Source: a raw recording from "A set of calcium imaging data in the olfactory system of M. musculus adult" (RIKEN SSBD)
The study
In vivo two-photon GCaMP imaging of the adult mouse olfactory system, from sensory neurons to mitral/tufted (M/T) cells, compares activity during nasal airflow and during odors at several dilutions.

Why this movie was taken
It is one of many recordings, here benzaldehyde 1:10000 with continuous airflow replacing sniff pulses; a companion used periodic airflow (one artificial sniff per 0.6 s). Odor, dilution and airflow are inferred from file labels; the odor itself may be pulsed. The cells are olfactory bulb M/T cells, inferred to be dendrites in glomeruli; GCaMP variant not recorded. Both panels show the same 509 x 24 µm strip, 0.66 µm per movie pixel. Top: gray GCaMP fluorescence (brighter with higher calcium), fixed contrast, lightly smoothed. Bottom: dF/F against the 41-46 s mean, 4 µm blur: black no change, red +30%, yellow +80%, white +150% or more, blue -25%, cyan -50%. 188 frames, 0.106 s apart, each the mean of 3 scans, cover 41.0-60.8 s of a 315 s recording. The first of six odor presentations is inferred at about 48 s; no stimulus or breathing trace exists. There is no motion or bleaching correction, and detector offset is not subtracted.

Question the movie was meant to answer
Does M/T calcium fluorescence change around odor presentation under continuous airflow, and if so where, when and in which direction?

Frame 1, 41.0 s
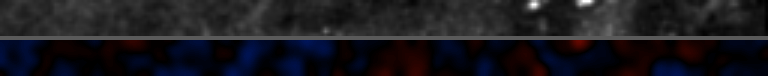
Mitral and tufted cells, the output neurons of the olfactory bulb, are resting here before the inferred first benzaldehyde presentation at about 48 s. Each usually sends one apical dendrite into a single glomerulus, where axons of sensory neurons sharing one odorant receptor release glutamate onto its tuft. Depolarization and spikes admit calcium, which GCaMP reports; periglomerular, short-axon and granule cells feed inhibition back, so an odor can raise or lower calcium. Breathing normally packages this input into sniffs, and sensory neurons also respond to air pressure in other work. Steady airflow removes the artificial sniff rhythm, so the recording tests what odor does without it.

The faint, finely textured fluorescence fits densely packed dendrites, with darker gaps that are probably vessels or spaces between tufts, though a 24 µm strip cannot outline whole glomeruli. Two compact, very bright spots could be strongly labelled processes or small cell bodies, high-calcium cells, or autofluorescence. Relative to the 41–46 s mean, calcium departs only weakly, in small patches of both signs with no coherent tuft-sized domain. That is expected inside the baseline window and looks mostly like photon noise, perhaps with some spontaneous activity. Low dF/F means unchanged, not silent: tonic firing could be hidden in the baseline.

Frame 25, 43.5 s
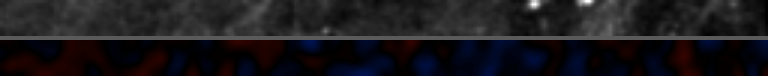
The mitral and tufted cells stay at rest, and no tuft-sized region shows a calcium change that lasts. Weak patches of both signs reverse within about 0.4 s instead of growing or decaying in place. A spike burst would normally leave a GCaMP transient that decays over several hundred milliseconds, so photon noise explains most of this flicker. The nearest thing to shared activity is a faint rise across roughly the first 140 µm of neuropil at 42.7 s, mostly gone by 43.1 s. It could be a brief spontaneous input shared by neighbouring tufts, but a slight focus shift would look similar, and it is too weak and short to count as a response.

The oblique, process-like streaks and the two bright spots hold their place and brightness, so the plane is stable enough to follow the same dendrites into the odor period. Steady airflow produces no obvious rhythm here, although tonic drive from it would be hidden in the baseline.

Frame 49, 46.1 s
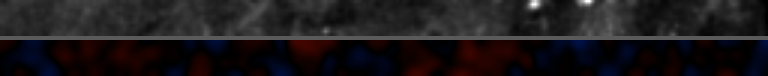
The mitral and tufted cells remain near baseline, but one group of dendrites may have been briefly active together before the inferred odor time. A stretch of neuropil about 70 µm long, ending at the dark gap beside the two bright spots, rises faintly at 44.8 s and peaks at 45.2 s, still below +30%. By 45.7 s it is back at or slightly below baseline, and a weaker, patchier rise appears there at 46.1 s.

This is the most tuft-like candidate so far: its size is plausible for part of a glomerulus, and the rest of the strip does not rise with it. Sister cells sharing a glomerulus are coupled by gap junctions and spilled-over glutamate in other work, so spontaneous input could recruit them together. The quick fall would suit a short burst seen by a fast GCaMP, but noise or local movement remains possible. Elsewhere the weak flicker continues, so this excursion sets a caution for judging small odor responses.

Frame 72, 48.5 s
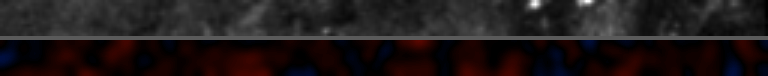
The mitral and tufted cells have no clear odor response yet, although the inferred onset at about 48 s has just passed. By 48.5 s faint rises of only a few percent outnumber dips along most of the strip, covering about three quarters of it, whereas dips were slightly more common from 48.1 to 48.4 s. This could be the first shared depolarization, but equally a focus shift or noise; an odor-driven rise should persist and strengthen in particular tufts. Silence this soon would not mean insensitivity, because odor must travel down the tubing, dissolve in mucus and drive receptor transduction before glutamate reaches the tufts, and dilute odor usually acts more slowly.

The bright dendritic column beside the second bright spot dips by under 5% from 46.5 to 47.1 s, rises at 47.3 s and dips again from 48.1 s. Such reversals argue against sustained inhibition; noise or slight movement of the neighbouring spot could contribute. The 70 µm stretch flagged at 45.2 s shows no second burst of that size, so its spontaneous activity remains a single unconfirmed event.

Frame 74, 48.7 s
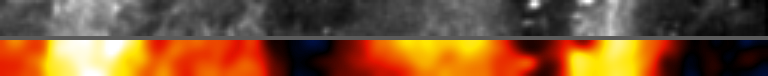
The mitral and tufted dendrites now respond, abruptly and in separate domains. Between 48.5 and 48.6 s calcium climbs together in at least three stretches, and by 48.7 s it is still rising. The strongest, about 65 µm wide near one end, averages about +115% and approaches +150% in its core; the stretch before the two bright spots averages about +60% and the dendritic column beyond them about +80%. Neuropil flanking the strongest domain rises less, to about +40%, and starts slightly later, perhaps a weaker neighbouring glomerulus.

The intervening gap and the far end stay near baseline, and the isolated bright spot neither brightens nor moves, which argues against a focus shift; the second spot lies against the responding column and rises with it. The near-simultaneous start suggests that sensory axons released glutamate in several glomeruli at once, with benzaldehyde driving several receptor types. A pressure change from odor switching could also contribute, as no stimulus trace exists.

The stretch flagged at 45.2 s responds as a unit, so it is a functional domain, though its earlier rise could still have been flicker.

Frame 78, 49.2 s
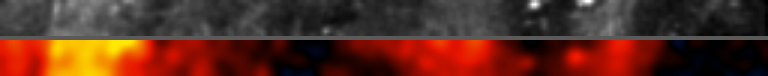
The mitral and tufted cells reach peak calcium at about 48.8 s and are already recovering by 49.0 s, so this is a brief burst, not a plateau. The strongest domain averages at least +130% at its peak, with its core at the display limit of +150%. At 49.2 s it still holds roughly +60–70%, nearly half its peak, while the stretch before the bright spots and the dendritic column are down to about +25–30% or less. The neuropil beside the strongest domain starts a little later but peaks in the same frame as the rest, then falls to about +10–20%, its far side first. It clears like the other weaker stretches, so only its later start hints at a distinct, weaker tuft.

Such a fast, shared fall means that spiking has probably dropped sharply, letting pumps clear calcium and GCaMP dim. Periglomerular and granule cell inhibition, or GABA acting on sensory axon terminals, could cut the burst short. A brief odor or pressure pulse, or residual breathing, would do the same; a repeating burst would favor rhythmic input. The dark gap's slight dip is too weak to call inhibition.

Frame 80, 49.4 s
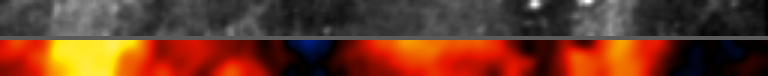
The mitral and tufted cells fire a second burst before the first has fully cleared. Calcium reaches a trough at 49.3 s, with the strongest domain still near +40–45% and the other two responding stretches at about +10%. By 49.4 s all three jump together, the strongest to about +80–90% and the others to roughly +35–50%. The isolated bright spot stays unchanged, which argues against a focus shift.

The same tufts reignite about 0.7 s after the first onset, so the odor drive probably did not end: the earlier fall was a pause, not the end of the response. Joint timing across separate domains favors a shared rhythmic input, such as residual breathing or pulsed odor delivery, though inhibition alternating with bursting by external tufted cells could also pace it. Two bursts do not yet establish a rhythm.

The dark gap averages only about 2–3% below baseline through both frames, no more than its flicker before the odor, so it gives no sign of lateral inhibition.

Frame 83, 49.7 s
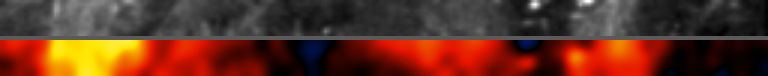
The mitral and tufted cells complete a second burst that repeats the first in place and shape but not in full size: calcium peaks at 49.5 s, about 0.65 s after the earlier peak, and is already falling at 49.6 s. The strongest domain averages about +117% and the dendritic column about +80%, close to 90% of their first peaks. The stretch before the bright spots reaches only about +60%, against +84% before, and the flanking neuropil is similarly reduced. By 49.7 s the three main stretches have dropped to roughly +70–80%, +35% and +27%. Since this burst started on leftover calcium, its own rise is smaller still, about 55–75% of the first. So sensory adaptation, local inhibition or a weaker packet of odor has already reduced the response, unevenly among tufts.

Peaks shared within one frame point to common, rhythmically packaged input, with local inhibition perhaps shortening each burst. The interval is within one frame of the companion's 0.6 s artificial sniff, so timing alone cannot separate leftover airflow pulses from breathing, pulsed odor or the bulb's own rhythm. No such rhythm was visible here before the odor.

The neuropil beside the strongest domain again starts late but peaks with the others. The dark gap stays within its flicker.

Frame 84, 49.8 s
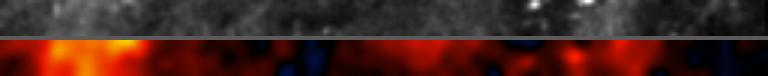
The mitral and tufted cells keep clearing calcium after the second burst, and unevenly. At 49.8 s the strongest domain still holds about +45%, down from about +70%, with one corner near +75%, while the stretch before the bright spots and the dendritic column drop to roughly +10–20%. The flank of that stretch nearest the spots falls fastest, from about +20% to near +5% in one frame, leaving its centre raised.

Spiking has probably paused in the weaker tufts while pumps remove calcium. The strongest domain's slower proportional decline could mean lingering firing, prolonged glutamate or a larger calcium load. The fast flank may hold thinner dendrites, which clear calcium quickly, or just the tuft's weakly driven edge, where noise weighs more.

Scattered weak dips in the dark gap and at the far end remain flicker-sized, so they do not show inhibition. If a shared rhythm drives these tufts, a third burst should begin near 50.1 s.

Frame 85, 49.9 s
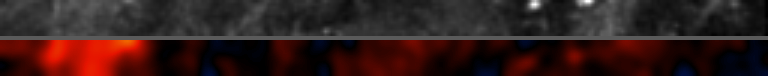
The mitral and tufted cells are still in the pause between bursts, and calcium is falling in all three responding stretches with no sign of a third burst. The strongest domain drops to roughly +25%, with one corner near +50%, while the stretch before the bright spots and the dendritic column are down to about +3–10%, little above the flicker.

The strongest domain has already fallen below its 49.3 s trough of about +40–45%, at the same delay after the peak, so calcium is not building from burst to burst and firing is probably at least as well interrupted as before. It loses about 40% of what remains in each step, a decay over a few hundred milliseconds that pumps and a fast GCaMP could produce without new spikes. The weaker tufts lose well over half in this step, so some lingering firing or glutamate in the strongest domain is still possible, though a larger calcium load would also slow its clearance.

Weak dips between domains remain scattered, so they still do not demonstrate inhibition.

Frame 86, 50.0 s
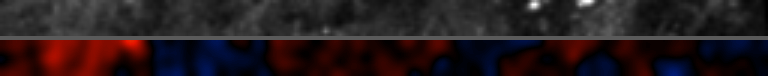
The mitral and tufted cells fall into a deeper pause than after the first burst. The strongest domain halves in one step to about +13%, with one corner still near +30%, while the stretch before the bright spots and the dendritic column are within flicker of baseline. The pause after the first burst bottomed out at about +40–45%, but a new burst interrupted that fall; here nothing renews the firing, and calcium was already lower at the same delay after the peak, perhaps because firing stops more completely.

The strongest domain's fractional loss grows slightly with each step, from about 40% to nearly 50%. Simple clearance of a large load to baseline would keep it constant, so tapering spikes, or a fall toward a sub-baseline level, would fit.

Neuropil between this domain and the middle stretch dips by about 3–5% over roughly 70 µm. Post-burst inhibition of tonic firing is possible, but slight strip-wide dimming could do the same, and the dip must last to count. No third burst has started.

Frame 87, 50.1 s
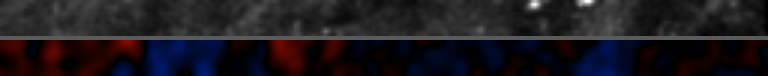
The mitral and tufted cells have nearly finished clearing the second burst's calcium, and no third burst has begun. The strongest domain drops to about +4%, with only its corner near +15%. The stretch before the bright spots is at or slightly below baseline. Near-complete recovery in about 0.6 s suggests that odor-driven spiking has largely stopped, and argues against a tonic plateau beneath the bursts.

The neuropil next to the strongest domain is about 5% below baseline for a second frame, and the dendritic column now joins it. Because a patch between them stays about 5–7% up, uniform dimming explains these dips less well. Post-burst inhibition or withdrawn sensory drive could be exposing tonic firing that the baseline includes, but these changes are small and the column dipped similarly before the odor, so this is only a candidate. The expected third burst is due about now, and its absence over the next few frames would weaken the rhythm idea.

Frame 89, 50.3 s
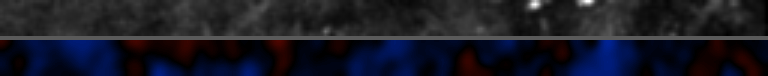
The mitral and tufted cells of the strongest domain finish clearing burst calcium and pass below baseline. That domain reaches zero to slightly negative at 50.2 s, and by 50.3 s its core sits about 7% down, beyond anything it showed before the odor. Clearance alone should stop at baseline, so a real undershoot would mean that resting calcium included some tonic firing, now suppressed by local inhibition, by the cells' own afterhyperpolarization or by weaker sensory drive. This would fit the sub-baseline target suggested at 50.0 s, but one clear frame is not enough.

The dendritic column has now been low for three frames, reaching about -8% overall and -10% at its centre, deeper than its pre-odor dips of under 5%. It is therefore also a candidate for post-burst suppression. The neuropil beside the strongest domain recovers to near baseline, so its case weakens. The far end stays flat, which makes uniform dimming unlikely.

No third burst has started about 0.9 s after the second began, so a regular 0.7 s rhythm looks less likely, though a late or weaker cycle remains possible.

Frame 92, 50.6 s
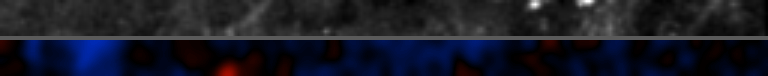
The mitral and tufted cells of the strongest domain now hold calcium below baseline, making a post-burst undershoot more credible there. A core about 35 µm wide stays low in every frame from 50.3 s and deepens steadily from about -7% to -11%, down to -13% at its centre, by 50.6 s; before the odor it never fell more than about 3%. The most excited dendrites thus show the clearest suppression, as local periglomerular or granule cell inhibition, afterhyperpolarization or withdrawn tonic sensory drive would predict. The far end stays flat, so general dimming is unlikely, though local focus drift is not excluded.

The dendritic column instead recovers, from about -8% to near -2%. Its undershoot was smaller and lasted only about 0.5 s, but it went deeper than the column's flicker before the odor.

No third burst has started about 1.3 s after the second began, so a steady 0.7 s rhythm is now unlikely, unless input packets have become too weak to drive the tufts. One small patch between domains, which had dipped slightly after the bursts, has risen for two frames to about +20% at its brightest. It is too local to count as a shared burst.

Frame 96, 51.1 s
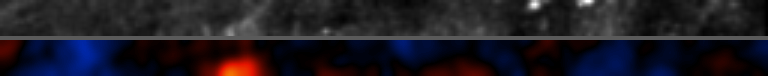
A delayed calcium rise is building in a small group of dendrites between the strongest domain and the middle stretch, while the main burst domains stay quiet. At its brightest it grows from about +20% at 50.6 s to roughly +50% by 51.0 s and holds at 51.1 s, widening to about 25 µm at the base of an oblique process. The same neuropil rose by about 45% in both shared bursts and then fell slightly below baseline, so this is a second, slower phase rather than a first response. The ramp suggests accumulating spikes or prolonged glutamate instead of a synchronized burst. It could be one late-firing tufted cell within already active neuropil, the edge of a later-recruited glomerulus or rebound from inhibition. The strip edge cuts it off, and a local shift of the process remains possible.

The strongest domain's core reaches about -13% at 50.8–50.9 s and is near -9% at 51.1 s, so it has been low for some 0.8 s, which strengthens the case for suppressed tonic firing. The dendritic column stays within about 5% of baseline. No third shared burst appears 1.7 s after the second began.

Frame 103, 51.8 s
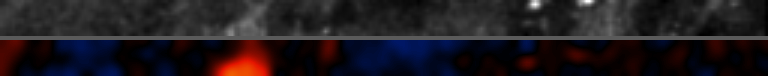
The late-responding dendrites between the strongest domain and the middle stretch now hold calcium high instead of bursting. The patch averages about +40–45% from 51.3 to 51.8 s, with its brightest part near +65–70% at 51.4 s, and spreads over about 30 µm. A burst here would probably have cleared largely within 0.5 s, as both earlier bursts did in this same patch, so these cells are probably still spiking or receiving prolonged glutamate. The bright spots and the neighbouring structures keep their places, which makes a local shift less likely, though slow focus drift could still contribute. Brief post-inhibitory rebound now fits poorly.

The strongest domain's core stays below baseline but recovers gradually, from about -13% to around -5%, some 1.5 s after the undershoot began. That slow return suits waning inhibition or afterhyperpolarization, or resuming tonic drive. The dendritic column is back near baseline. A broad, weak dip of about 4–5% in the neuropil between the dark gap and the middle stretch has lasted since 50.3 s; because that neuropil also burst, it could be its own post-burst undershoot as well as lateral inhibition. No third shared burst appears.

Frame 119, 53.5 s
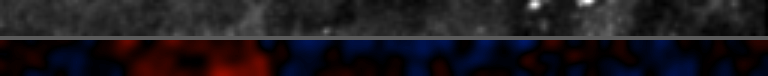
The late-responding dendrites now wind down, and gradually. Their average falls from about +40% to roughly +25% by 52.6 s and +12–15% by 53.0 s, then stays slightly raised. The shared bursts cleared within about 0.6 s, so this roughly 1.2 s decline suggests that spiking or glutamate input tapered rather than stopped abruptly. Lingering odor in the mucus or weakening sensory drive could do this. At 53.5 s a faint rise of about 5% also covers the neuropil toward the strongest domain, but one frame cannot show recruitment.

The broad dip between the dark gap and the middle stretch keeps its place at about -4 to -6% until 53.3 s, then weakens. Such persistence makes reduced tonic activity plausible, through lateral inhibition or a slow undershoot after its own bursts, although local focus drift remains possible. The strongest domain's core is back within a few percent of baseline from about 52 s, while its outer edge stays about 4–7% low until 53.3 s, so recovery there is slower. No third shared burst appears.

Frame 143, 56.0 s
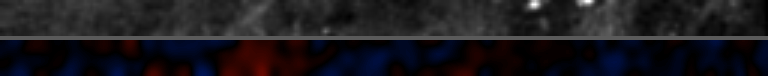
The late-responding dendrites keep winding down slowly, with one small upward fluctuation. From about +12–15% they reach +16–20% on average at 53.6–53.9 s, with the brightest part near +30% beside the oblique process, fall back to about +10–12% by 54.2 s, and then decline to roughly +5–9% between 55 and 56 s. The brief rise is only slightly larger than the flicker, so a weak renewed discharge is possible but not shown. Each burst cleared within about 0.6 s, so slow clearance alone fits the long tail poorly; low-rate spiking or lingering glutamate is more likely, though slow focus drift could leave a similar offset.

The faint rise toward the strongest domain is only about 2–4% at 53.9 s and patchy by 54.3 s, so it was not lasting recruitment. The strongest domain's core stays near baseline apart from dips of up to 4%, and its edge, about 4–6% low at 54.1–54.4 s, returns to baseline by 55 s, so the suppression has probably lifted. The weak dip beyond the dark gap fades to within flicker by about 55.5 s, leaving lateral inhibition unproven. No third shared burst appears.

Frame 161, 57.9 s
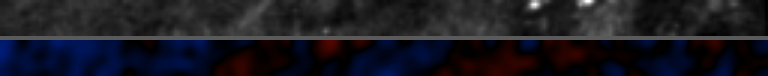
The late-responding dendrites gradually lose their low, lasting calcium rise, as expected if residual spiking or glutamate input finally fades. They stay near +5–8% until about 57.1 s and are close to flicker afterwards, strongest beside the oblique process. At 57.0 s a weak rise spreads about 75 µm toward the strongest domain while the dendritic column dips by about 5%. A speck near the oblique process blurs in that frame, and both changes are largely gone by 57.3 s, so slight movement explains them better than recruitment or inhibition.

The strongest domain's end of the strip dips slightly at 57.6 s and more uniformly at 57.9 s, by about 5% over roughly 130 µm. That is deeper than its pre-odor flicker, but the spread beyond the original core suggests a general change such as focus drift rather than renewed suppression of one tuft. No third shared burst appears.

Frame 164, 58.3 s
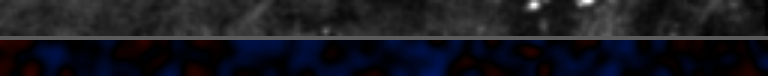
The mitral and tufted cells are back in a near-resting state, with no burst and no lasting domain-specific change. The late-responding dendrites lose their last slight rise: the patch beside the oblique process is gone by 58.0 s and averages 1–3% below baseline to 58.3 s. Their residual spiking or glutamate input has therefore probably ended, some 10 s after the inferred odor onset.

The dip at the strongest domain's end weakens at 58.0 s, returns at 58.2 s as part of a dimming of about 3% along most of the strip, then largely lifts by 58.3 s, leaving faint patches of both signs. Renewed inhibition confined to that tuft should not spread and reverse this way. Bleaching cannot explain the quick recovery either; a small focus shift, blood-flow change or noise fits better. The faint rise in the stretch before the bright spots vanishes within one frame, so it was flicker.

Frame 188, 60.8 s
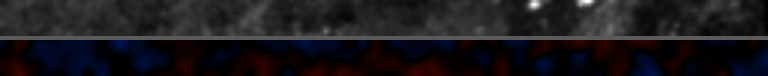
The mitral and tufted cells stay near rest to the end of this excerpt, with no burst and no lasting rise in any domain. The late-responding dendrites show only a patch of about +10% at the base of the oblique process at 59.1 s, nearly gone by 59.5 s. It could be a few stray spikes, but is too small and brief to show renewed odor drive. A rise of about 5% in the strongest domain at 60.0 s fades by 60.4 s. That domain's end is about 2–4% low from 58.7 to 59.5 s and near baseline at 60.8 s. The strip as a whole ends within about 1% of its starting level, so bleaching is negligible, and any lingering suppression is too small to separate from flicker.

Over this single inferred presentation, calcium rose in two brief bursts shared by separate tufts from 48.6 s, the second smaller, then slowly from about 50.5 s in one small patch that had also burst. The strongest tuft's undershoot, about 13% at 50.8–50.9 s, is the clearest decrease. Whether benzaldehyde or a pressure change drove the bursts needs the later presentations and a breathing trace.

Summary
Mitral and tufted cells carry the bulb's output. Sensory axons excite their dendritic tufts within glomeruli, local interneurons inhibit the circuit, and GCaMP reports the resulting calcium. From 41.0 to 48.5 s the dendrites showed only weak, reversing flicker, with no 0.6 s sniff rhythm. At 48.6 s calcium rose together in three separate stretches and in neuropil flanking the strongest, peaked near 48.8 s at up to +150% or more, and fell. A second burst in the same places peaked about 0.65 s later and cleared by about 50.1 s; the strongest domain and the column reached about 90% of their first peaks, the middle stretch only about 70%. Shared timing suggests common packaged input, with inhibition possibly shortening each burst; no third followed. The strongest domain's core then dipped about 13%, mostly recovering by 52 s. A small patch between domains, which had joined both bursts at about +45%, rose again slowly from about 50.5 s, averaged about +40–45% at 51.3–51.8 s and tapered away by 58.0 s, probably reflecting prolonged firing or glutamate. By 60.8 s the dendrites were near rest.

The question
Partly. M/T calcium clearly changes around the inferred odor time, mainly upward. At 48.7 and 49.5 s it rises in the strongest domain with its flank, the stretch before the bright spots and the dendritic column beyond them, while the dark gap and the far end barely change. At 51.8 s the late patch is high and the main burst domains are not. One decrease is well supported: the strongest domain's core at 50.6–51.1 s falls several times further than its pre-odor flicker. In the companion with periodic airflow, which shows the same field, the same domains burst twice, the same core undershoots and the same patch rises late, so these features are not drift in one recording. There, calcium follows the 0.6 s sniff before and after the bursts; here it does not. Steady airflow thus removes the sniff rhythm but not the pair of bursts. One presentation of each, without stimulus or breathing traces, still cannot attribute the changes to benzaldehyde.

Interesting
1. Separate domains burst together twice, about 0.65 s apart, then stop. With no sniff rhythm in the baseline, leftover airflow pulses look unlikely; residual breathing, pulsed delivery or bulbar circuitry could pace them. The paired timing is clear; its cause is not. Airflow-driven glomeruli are known from other work (PMC13116878), so record breathing, nasal pressure and odor concentration, include blank-valve trials, and compare all six presentations.

2. The late patch bursts with its neighbours, then ramps again about 2 s after the bursts begin and stays raised for seconds. In the companion its late rise is modulated at the sniff rate, which suggests continuing sensory drive. It could be a late-firing tufted cell or the edge of a slowly recruited glomerulus. I am confident of the delayed rise, less that it is one cell or odor-driven. Test more repeats, image a wider field and label single cells, with sensory axon imaging for input timing.

3. The most excited domain shows the deepest undershoot, as if tonic firing were suppressed by inhibition, afterhyperpolarization or lost sensory drive. I am fairly confident of the decrease, which recurs in the companion, but not of its cause. In other work, seeing such suppression with GCaMP depended on each cell's baseline activity (PMC6597857). A calcium-insensitive marker, electrical recording and local GABA receptor block would help separate the causes.

